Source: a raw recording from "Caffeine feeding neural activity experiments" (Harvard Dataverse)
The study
Five starved, tethered female Drosophila were imaged in 4-min trials before, during and after drinking sucrose alone (one fly) or sucrose with 8 mg/ml (one) or 40 mg/ml caffeine (three). Controls are pre-feeding trials and the sucrose-only fly; trials of one fly are repeated measures.

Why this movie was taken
It is a post-feeding trial, starting 4.8 min after the start of the 4-min trial in which the fly was fed 40 mg/ml caffeine + 8 mg/ml sucrose. All neurons express GCaMP6f and tdTomato. Top left: two-photon cross-section of the cervical connective (axons between brain and nerve cord), dorsal up (inferred), 0.48 µm/px across; green GCaMP6f (calcium), magenta tdTomato (anatomy), not motion-corrected. Top right: motion-corrected GCaMP dF/F; black 0 or less, blue 40%, red 100%, orange 200%, yellow 300%, white 400% or more; F0 comes from this trial's dim frames, and residual motion can mimic signal, mainly at edges. Bottom: synchronised side view on an air-supported ball, head right, scale unknown. 243 frames, 0.986 s each, cover 0-239.5 s; each averages 16 scans, and the side camera is averaged likewise, so steps are not resolved.

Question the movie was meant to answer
What activity, if any, occurs across the connective after high-caffeine feeding, where and when, and how does it relate to behaviour?

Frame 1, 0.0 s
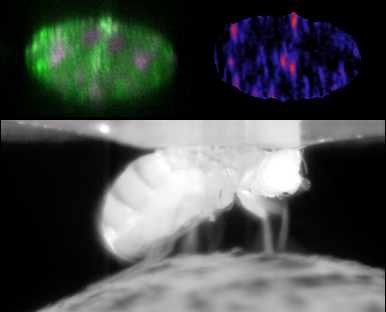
The cervical connective is the fly's only major neural link between brain and nerve cord, with a few thousand axons cut here in cross-section: about 1,300 descending, 1,800 ascending and 550 sensory ascending, the descending ones lying more dorsally and the ascending ones more ventrally [PMC12222017]. Descending axons carry commands for walking, grooming and posture, while ascending axons return information about the limbs and body. Spikes open voltage-gated calcium channels, so GCaMP6f brightens in active axons, whereas tdTomato should stay steady. The paired, round profiles near the dorsal midline, dim in GCaMP, are probably giant fibre axons.

Caffeine could alter this traffic in several ways. In other work its targets include adenosine receptors, phosphodiesterases and ryanodine receptors, and in flies it keeps animals awake through dopamine, without needing the one known adenosine receptor [PMC4751479]. The test is whether, minutes after the meal, axons fire in normal behaviour-linked groups or show calcium changes unrelated to movement.

For now the fly is probably already moving. Its forelegs are outlined, but its hind legs smear and the ball's pattern is blurred along its rotation. Most of the connective lies below about 40% dF/F, with spots near 100% at the dorsal midline, centre and one lateral side; a single frame cannot tell firing from noise or motion. The abdomen is rounded and distended, consistent with a recent meal, though this frame alone cannot prove that.

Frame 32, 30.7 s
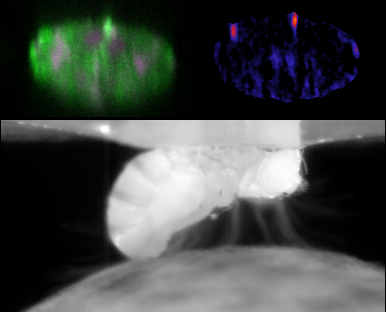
The fly moves its legs vigorously, probably mostly walking, and three small axon groups show strong calcium signals, first together and then apart. From 2 to 13 s the dorsal midline, dorsolateral and opposite lateral-edge sites are all high, mostly 100-200% dF/F. The dorsolateral and edge sites then fall to about 60% by 16.8 s, while the dorsal midline alone climbs above 200% and holds until about 19 s. In those seconds the forelegs reach forward instead of folding under the head, and the hind legs sweep out behind the abdomen. From 22.8 s the order reverses: the dorsolateral group recovers to about 170%, the midline drops to about 50%, and it peaks again at 29.7 s. None of the three simply tracks leg movement, since the legs and ball blur throughout.

The central spots are near 100% at first, weaken by 15 s and return at 21.8-24.7 s, when the forelegs fold under the head again, so they are more than single-frame noise. tdTomato at these places changes far less than GCaMP, so calcium, not displacement, explains most of the signal.

The mean over the rest of the connective is about 20% at 2-5 s and halves by 16 s. The putative giant fibres stay dim. Activity this patterned fits motor commands or limb feedback; a brief, faint general elevation is present at the start, but nothing ties it to caffeine.

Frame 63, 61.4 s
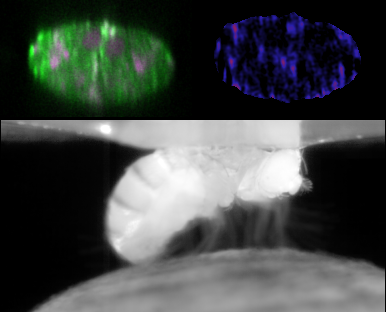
Different axon groups trade dominance while the fly keeps moving, so the activity looks like separate channels rather than one shared caffeine-driven rise. The dorsal midline group rises only in brief episodes, at about 160% at 34.6 s and 105% at 42.6 and 51.5 s, with near-baseline gaps at 40.6 and 53.4 s, then peaks above 220% at 55.4-56.4 s. The dorsolateral and opposite lateral-edge groups do the reverse: they are high together from 38.6 to 52.5 s, at about 125-200% and 95-175%, and fade over the next four seconds as the midline takes over.

The abdomen stays curled toward the ball, so abdominal posture does not explain the switching. Leg pattern may. At the late midline peak the forelegs reach forward and the hind legs sweep behind the abdomen, whereas the dorsolateral and edge groups are strong while the forelegs are folded under the head. At 47.5 s the fly nearly pauses, with its hind and middle legs outlined and the ball pattern clear, yet this pair stays near 150%, so the signal outlasts the stepping itself by at least a moment.

By 61.4 s all three have subsided to below 70%. The dorsal midline still looks bright in raw GCaMP, so part of its raw brightness is resting fluorescence and only its changes report activity. The putative giant fibres remain dim.

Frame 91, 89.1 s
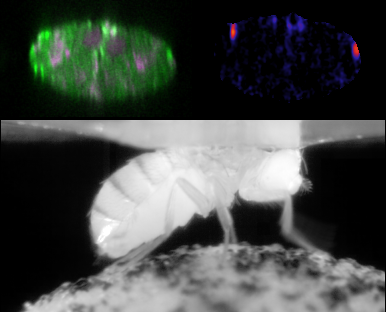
The fly makes its first clear stop at 63.3-64.3 s, and the connective quiets with it. Ball and legs turn sharp, and by 64.3 s the dorsolateral axons have fallen from about 75% to 20% dF/F while the other sites lie near or below 40%. Movement resumes at 65.3 s, and every group comes back at its own time. The central spots return first, near 100% at 66.3 s, and again at 73-75 and 84-87 s, fading around 78-80 s although the legs still move. The dorsal midline peaks alone, near 190%, at 81.2 s, again with hind legs sweeping behind the abdomen.

The dorsolateral and opposite lateral-edge axons climb together from about 83 s, while the fly is walking, and reach about 160% by 87-88 s. They are still at about 135% and 120% at 89.1 s, when the ball's texture and the hind and middle legs are sharp and the rest of the connective is near baseline. Their signal therefore starts during movement and outlasts it, as calcium left over from recent firing would. A signal for stopping, posture or foreleg movement is also possible, since one foreleg still blurs and the abdomen has partly uncurled, but stopping cannot explain the rise that came before it.

The central spots, by contrast, are gone within the first still second. Distinct groups still favour behaviour-linked traffic over a uniform caffeine effect.

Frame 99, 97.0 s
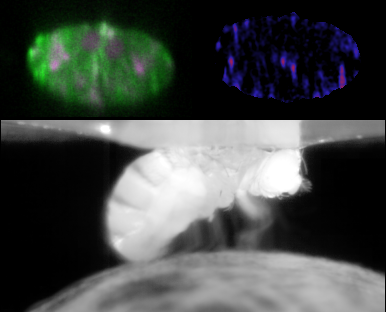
The dorsolateral and opposite lateral-edge axons rise with a burst of walking and then decay through the stop that follows. After the earlier stop they fade from about 80% at 90.1 s to 20-40% at 91.0 s, while the fly still mostly stands. They rise again in the walking burst at 92.0 s, to about 55-75%, peak at 93.0 s just as the fly halts, and sink through 94.0 s to baseline by 95.0-96.0 s. A forward foreleg sweep is widest at 93.0 s and narrows over the same seconds, so foreleg movement could contribute. But the axons already respond in the burst, before the sweep, and a two-to-three-second decay is what a slow fall in calcium after walking would look like. The axons could carry a command or feedback for that burst.

The central spots reach about 70% in both locomotor bursts, at 92.0 and 97.0 s, and vanish between them, which ties them to vigorous walking with little lingering. Raw GCaMP blurs in the same frames, yet tdTomato at the centre does not brighten, so blur alone is an unlikely source.

The near-baseline connective at 96.0 s argues against a connective-wide calcium rise that persists through standing, although a constant elevation would be hidden in F0.

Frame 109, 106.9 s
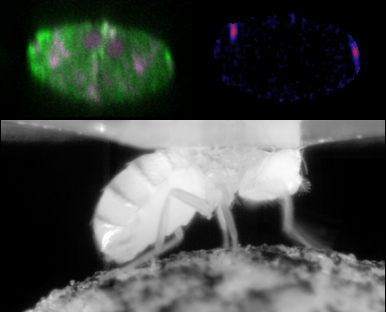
The fly walks through a bout and then stops, and its axon groups hand over again. During the walking, the dorsal midline group climbs to about 110-120% dF/F at 100.9-101.9 s, then falls back to about 50% while the legs still move, so it does not simply report locomotion. The central spots reappear at the same sites at 100.0, 103.9 and 104.9 s and vanish at the stop. tdTomato shows no matching rise at the centre, which again favours activity linked to walking over motion.

The dorsolateral and opposite lateral-edge axons rise together at 104.9 s, to about 85%, while ball and legs still blur. They exceed 100% at 105.9 s as the fly slows, and are still near 95% at 106.9 s, when it stands with its abdomen partly uncurled and a foreleg moving. As before, they start in the last second of walking and carry over into the stop. A wide reach ahead of the head at 103.9 s came with only about 40%, so forward reaching alone is a poor predictor. Not every stretch of walking recruits them: they sink to about 15% at 102.9 s in the middle of the bout, so they follow some phase of it that the averaged frames do not resolve.

The otherwise quiet connective at the stop again shows no lasting global calcium rise.

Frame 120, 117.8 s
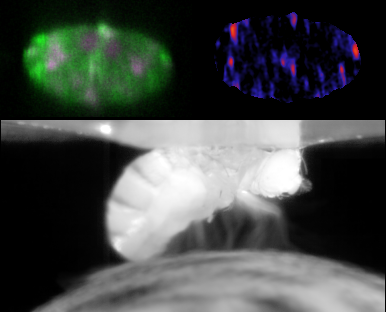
The fly alternates brief walking bursts with standing, and its axon groups follow with two different time courses. In the bursts at 108.9, 113.8 and from 116.8 s, the ball blurs, the abdomen curls, and the central spots return together with a spot toward each lateral side; all are gone within about a second of each stop. Raw GCaMP blurs in each burst, but tdTomato at the centre stays flat, so blur filling dark gaps is unlikely to create a central rise of this size. This strengthens the link to walking; the weaker lateral spots are less certain.

The dorsolateral and opposite lateral-edge axons start with each burst and outlast it. After the burst at 108.9 s they peak near 140% and 120% at 109.9-110.8 s and sink to about 25% by 112.8 s. The burst at 113.8 s lifts them again, to about 100% a second later, and the next burst begins before they have decayed. A foreleg also sweeps during these stops and quiets by 112.8 s, so this stretch alone cannot separate sweeping from calcium decaying after walking, but each rise begins in the burst itself. The dorsal midline group rises only in the last burst, to about 75%.

The near-silent connective at 112.8 s again shows no global calcium rise that outlasts movement.

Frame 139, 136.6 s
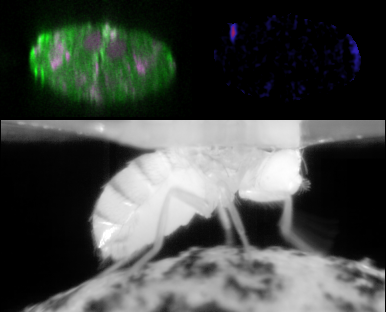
The fly walks through most of this interval, and its axon groups hand over again, from the dorsolateral and opposite lateral-edge pair to the dorsal midline and back. The pair fades from about 130% at 117.8 s to 20% at 122.7 s, while the midline peaks twice above 215% dF/F, at 119.8 and 123.7 s, dipping to about 105% between. Its raw GCaMP brightens too, supporting a real calcium rise. It falls to about 65% at 126.7 s and baseline by 128.7 s, although legs and ball still blur, so it probably carries a particular command or feedback signal within locomotion.

The central spots also thin out, from about 130 s almost to nothing, and return with the lateral spots at 131.6-134.6 s. During that return the forelegs are folded under the head, whereas in the second midline peak they reach forward and the hind legs sweep behind. Central and midline groups may therefore belong to different leg patterns within walking.

The dorsolateral axons climb with the central spots, reaching about 115% at 135.6 s as the fly slows. By 136.6 s it stands, its abdomen partly uncurled and one foreleg sweeping, and the dorsolateral axons are already down to about 70% and the opposite edge to 40%. Again the rise belongs to the end of walking. The putative giant fibres remain dim, and no global calcium rise appears.

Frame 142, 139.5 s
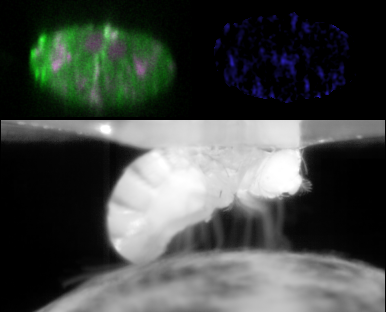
The fly goes from standing to vigorous locomotion, and its axons change in sequence rather than together. While the middle and hind legs hold the stance, the dorsolateral and opposite lateral-edge axons finish their decay, from about 70% and 40% dF/F at 136.6 s to 25% at 137.6 s and silence by 138.6 s. The foreleg sweep narrows over the same seconds, but a calcium signal dying away after the preceding walk explains the time course equally well.

At 138.6 s the ball and legs already blur and the abdomen begins to curl, yet the connective is almost at baseline. Only at 139.5 s, with the abdomen fully curled and all visible legs smeared, do weak central and lateral signals appear, mostly near 40%. GCaMP6f usually rises in well under a second, so these axons probably do not start the movement; they could carry feedback or follow vigor or posture. One-second averaging leaves the exact delay open. Raw GCaMP blurs in the same frame, but tdTomato at the central site stays level while GCaMP rises by about a third, so a real calcium rise is more likely than distortion.

The dorsal midline rises only slightly, and this faint, patchy change is not convincing evidence of a global caffeine-driven calcium rise.

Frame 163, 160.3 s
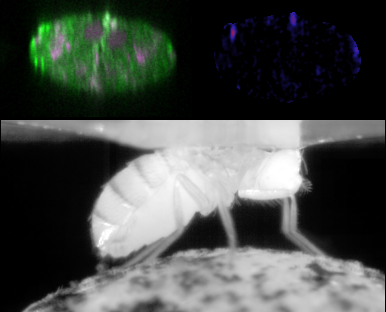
The fly sustains vigorous leg movement, probably mostly walking, with its abdomen curled, then stops, and its axon groups keep separate timing. The dorsal midline group builds over about four seconds to about 155% dF/F at 142.5 s, dips, and then holds near or above 200% from 148.5 to 151.4 s, when its raw GCaMP also brightens and the hind legs sweep out behind the abdomen. It is at or below about 50% at 146.5, 153.4 and 156.4 s although the legs still blur, so it probably carries an intermittent command or feedback signal rather than walking itself.

The central spots keep a different schedule, strongest at 142.5-145.5 s and 156.4-159.3 s with the forelegs folded under the head, weaker during the midline plateau, and gone at the stop. tdTomato does not rise at the centre, so connective motion is an unlikely source.

The dorsolateral axons, quiet through most of this long walk, rise in its last seconds to about 120% at 159.3 s, with the opposite edge near 75%. By 160.3 s the legs are sharp and the abdomen has partly uncurled, and they are already down to about 70% and 50%. Calcium decaying after recent movement therefore accounts for their presence in the standing fly better than a stop or posture signal. Continuous walking without them shows that locomotion alone is not enough. The quiet remainder again argues against a global caffeine effect that persists at rest.

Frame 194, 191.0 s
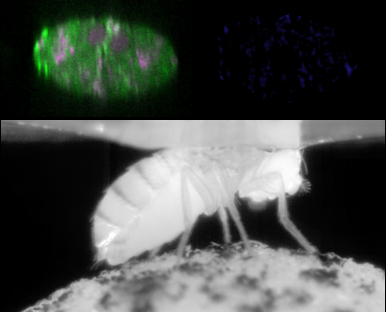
The fly now mostly stands with a quiet connective, broken by two short bouts of movement that each recruit the dorsolateral axons. These axons fade within two seconds of the stop at 160.3 s. When legs and ball move again from 167.3 s, they build for four seconds to above 200% dF/F at 171.2 s, with the opposite edge reaching about 85%, and decay to about 15% by 174.2 s after the fly halts. A smaller bout at 183.1-185.1 s lifts both to about 70-80%. Foreleg sweeping ahead of the head continues between and after the bouts, at 174-176 and 186-189 s, with almost no signal at either site. Foreleg movement is therefore not enough; the axons follow whole-body bouts, as a command or as feedback from the legs that push the ball.

Beneath the head, the proboscis extends as a blurred, pale cone at 165.3 and 181.1 s and shows a small bulge at 191.0 s, each time with the connective near baseline. That is plausible because the motor neurons that move it lie in the brain's subesophageal zone [PMC5315463]. Whether the meal or caffeine prompts these extensions is unknown.

Both bouts also bring a faint rise of about 10% in GCaMP across most of the connective, with tdTomato up by only 1-3%. It is probably real, movement-linked and brief, and does not show a sustained caffeine effect.

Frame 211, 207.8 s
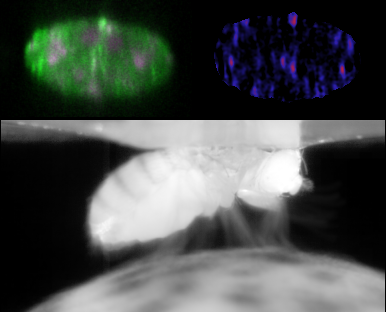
The fly keeps standing until about 203 s, moving its forelegs and repeatedly extending its proboscis, then fidgets and bursts into vigorous leg movement. The connective stays at baseline through the whole stand. The broad foreleg sweeps at 193.0 and 196.0 s evoke no dorsolateral signal, so foreleg movement alone clearly does not drive it. The proboscis extends or bulges beneath the head at 196.9, 199.9 and 201.9 s without visible change either. In other work one ascending group ramps up over trains of proboscis extensions [PMC10076225]; no such ramp is visible here, though a few thin axons could be lost in this population image.

The movement starts in stages. At 204.9 s the legs and ball blur briefly and dF/F rises only faintly; at 205.9 s the ball is sharp again and the signal is gone. Movement resumes at 206.8 s, as the proboscis bulges once more, and is vigorous by 207.8 s, when dorsal midline, central and lateral spots reach about 65-80%. The rise thus comes with the vigorous phase, within a frame or so of restarting, and not after a long delay. That fits feedback or an activity linked to vigor; averaging over a second cannot exclude a command.

Raw GCaMP blurs, but tdTomato at the central and lateral spots hardly changes. The abdomen is now raised off the ball with its underside more level. The putative giant fibres remain dim.

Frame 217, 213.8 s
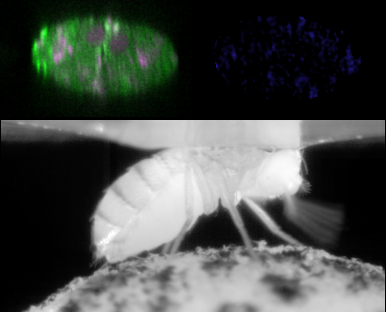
The fly ends its bout and returns to standing, and activity across the connective subsides with it. Leg and ball blur persist through 210.8 s. From 211.8 s the hind and middle legs hold the stance, and by 213.8 s the abdomen has lowered toward the ball.

The dorsal midline group, at about 75% dF/F at 208.8 s, drops to about 50% by 209.8 s while the legs still move, so again it does not simply report locomotion. A weak signal spreads across most of the connective at 208.8-210.8 s, then thins and reaches near baseline by 213.8 s. Averaged over the interior, GCaMP is about 11% up in those seconds while tdTomato changes by no more than 1%, so broad, movement-related activity is the best explanation and motion or focus a weak one. It is brief and ends with the bout, so it is not a sustained caffeine-driven rise.

The dorsolateral and opposite lateral-edge groups take no clear part in this bout, staying at or below about 50%. Isolated spots near 75-80% flicker for a second each at other places along the margin, at 210.8 and 211.8 s. A vigorous bout can thus pass without recruiting this pair. A foreleg still sweeps widely at 213.8 s with both sites silent, again showing that sweeping alone is insufficient.

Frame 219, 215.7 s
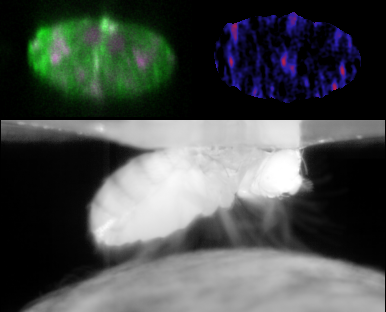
The fly goes from standing to vigorous leg movement, probably walking, and signal across the connective again builds after the movement has begun. At 214.8 s all visible legs and the ball already blur, and the abdomen is smeared as if starting to lift, yet dF/F rises only faintly. By 215.7 s the abdomen is clear of the ball, and the central, lateral and dorsolateral sites reach about 75-80%, with a weaker rise, near 60%, at the dorsal midline.

This repeats the order seen at 138.6-139.5 s. The signals could be feedback from the legs, or activity tied to the abdomen lift or a more vigorous phase, rather than the trigger for walking; with one-second averages, movement late in the first frame could exaggerate the delay. The GCaMP-bright profiles along one lateral edge smear together as the connective shifts, but smearing explains little of the rise: GCaMP at the central and lateral spots is about 40-80% above its standing level while tdTomato there changes by only a few percent.

The putative giant fibres stay dim, and the weak, movement-locked rise does not indicate a sustained caffeine effect.

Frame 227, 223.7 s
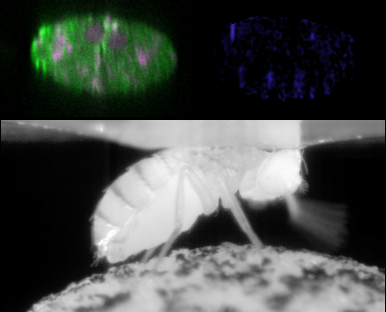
The fly winds down from vigorous movement to standing, and one axon group stays active until it stops. The dorsolateral axons climb from about 180% dF/F at 216.7 s to above 220% and remain there through 220.7 s, while the central spots shrink by 219.7 s as the ball slows and axon profiles sharpen in raw GCaMP. The dorsal midline is raised at 216.7-218.7 s, at about 80-110%, and the opposite edge peaks near 110% at 218.7 s, before fading well ahead of the dorsolateral site. The two lateral groups often rise together, but here they separate in duration.

A signal held at this level for four to five seconds needs continued firing, since GCaMP6f usually decays within about a second. It lasts as long as the ball keeps turning, slowly by 219.7-220.7 s, and falls to about 150% at 221.7 s, 85% at 222.7 s and 45% at 223.7 s once the fly stands. A wide foreleg sweep ahead of the head continues throughout that fall, so the signal does not report sweeping. It behaves as in earlier bouts: it builds during movement and decays over two to three seconds after the stop, as a locomotor command or leg feedback could, with firing that tapers or calcium that clears slowly.

The return to near baseline again argues against a global caffeine effect that persists at rest.

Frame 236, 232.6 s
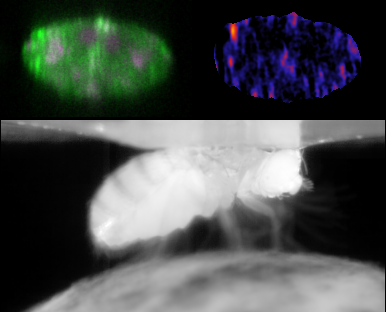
The fly alternates standing, a short bout of leg movement and then a stronger one, and only the stronger bout brings marked connective activity. While it stands, its proboscis extends at 225.6 s and bulges at 226.6 s with the connective near baseline, as expected for motor output generated in the brain.

At 227.6 s the legs and ball blur, but dF/F rises only to about 40-50% at the central and lateral spots. By 229.6 s the fly stands again, sweeping a foreleg, and the dorsolateral axons stay below about 40% throughout. They begin to rise as the ball moves again at 230.6 s and reach about 140% and 180% during vigorous movement at 231.6 and 232.6 s. They may follow the strength or duration of movement, or a particular leg or body adjustment; the abdomen is clear of the ball by 232.6 s. The brief bout and its stop leave them nearly silent, so neither stopping nor foreleg sweeping is what they report.

Central, lateral and dorsal midline spots rise to about 75-95% in the same vigorous seconds. Raw GCaMP blurs and the connective shifts, but tdTomato does not brighten at the central, lateral or midline spots, so distortion is a minor contributor. The putative giant fibres stay dim, and the rise remains movement-linked, with no sustained caffeine effect evident.

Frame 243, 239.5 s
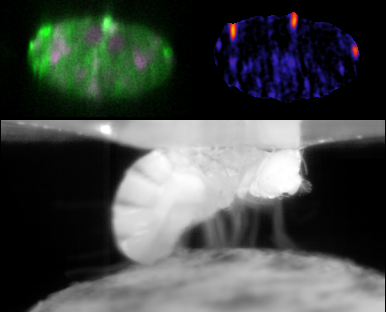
The fly ends the trial still moving its legs, and three axon groups are strongly active together: dorsolateral, dorsal midline and opposite lateral edge. The dorsolateral axons stay at about 150-230% dF/F as the abdomen swings from raised to curled against the ball, so abdominal posture does not explain them. The midline and opposite-edge groups dip at 234.6 s, although the ball still blurs, as the forelegs sweep ahead of the head, then climb to about 140-160% at 237.5 s. By 239.5 s the midline reaches about 180% while the opposite edge begins to fall, so the groups can fire together yet keep their own timing.

Raw GCaMP brightens far more than tdTomato at all three sites, making real calcium rises likely. The central spots are near 90% from 236.5 to 238.5 s with the forelegs folded under the head, and halve at 239.5 s as the midline climbs. tdTomato at the centre does not change, so this too is probably activity shifting between groups rather than distortion ending.

One limit applies to the whole case against a sustained caffeine effect: F0 comes from this trial, so a constant calcium elevation would be hidden. Within that limit the frames show mostly local, behaviour-associated activity and no strong connective-wide wave; caffeine's contribution needs the control trials.

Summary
The cervical connective carries descending commands and ascending limb and body feedback; GCaMP6f reports calcium in its axons, which usually rises with firing. The fly moves vigorously from the first frame, first stops clearly at 63-64 s, and until about 160 s alternates long movement with short stops. It then mainly stands, with bouts at 167-172, 183-185, 207-211, 215-220 and 228 s, and is moving again from 231 s to the end.

Three small axon sites dominate. The dorsal midline rises intermittently during movement (17-19, 55-56, 81, 120-124, 148-151 s), often when the forelegs reach forward and the hind legs sweep behind. The dorsolateral and opposite-edge sites usually rise together (r about 0.87), build during some bouts, and decay over two to three seconds after a stop. That tail, not foreleg sweeping or posture, explains their signal in a standing fly: once it has stood for about four seconds, sweeping forelegs evoke almost nothing there. All three sites are strong together at 2-13 s and near 239 s, so they are separable but not exclusive.

Central and lateral spots appear with vigorous movement, mainly when the forelegs fold under the head, and vanish at stops. At the centre, GCaMP rises by up to about 90% while tdTomato hardly changes, so this is probably calcium, not blur. The putative giant fibres stay dim.

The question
After high-caffeine feeding, activity is local and tied to movement: dorsal midline, dorsolateral, opposite-edge and central groups, each recruited by particular bouts or leg patterns. Movement also brings a faint rise of about 10% across the connective, brief and without a matching tdTomato change (168-170, 209-211, 217-221 s); it returns to within about 5% of the same level in every clear stand from 64 s on. No strong connective-wide wave occurs in any of the 243 frames. A sucrose-only trial (24 min after feeding) shows the same kind of movement-linked lateral and midline groups, the same decay after stops and an even larger mean rise during movement. All five trials compared, sucrose included, start with raised dF/F that soon falls. Nothing here therefore needs caffeine as its cause. These are single flies at different delays, and a constant elevation would be hidden in F0; the pre-feeding trials are needed.

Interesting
1. The dorsolateral and opposite-edge axons co-activate across the midline, yet the dorsolateral signal outlasts the other at 171-173 and 219-222 s, and vigorous bouts such as 207-211 s skip both. In other work paired moonwalker ascending neurons fire together when flies push the ball with all six legs [PMC6197219]; identity cannot be judged here. I am fairly confident of the calcium signal, much less of its function. Sparse driver lines with limb and ball tracking, plus silencing, could test this.

2. Signals often strengthen within about a second of movement onset (138.6-139.5, 214.8-215.7 s), and the dorsolateral site keeps building for four seconds. This could reflect limb feedback, increasing vigor or persistent state. Ascending neurons mostly encode behavioural states such as walking and resting rather than joint angles [PMC10076225]. Confidence in the order is moderate, because each frame averages a second. The original 16 Hz scans with ball velocity would resolve it.

3. Proboscis extensions occur in a standing fly with a quiet connective (165.3, 181.1, 199.9, 225.6 s), consistent with motor neurons in the brain [PMC5315463]. Some ascending neurons do ramp over extension trains [PMC10076225], but a few axons could escape notice here. The sucrose-only fly also extends its proboscis while standing, so the behaviour is not specific to caffeine. Counting extensions before and after each meal would show whether caffeine changes their rate.

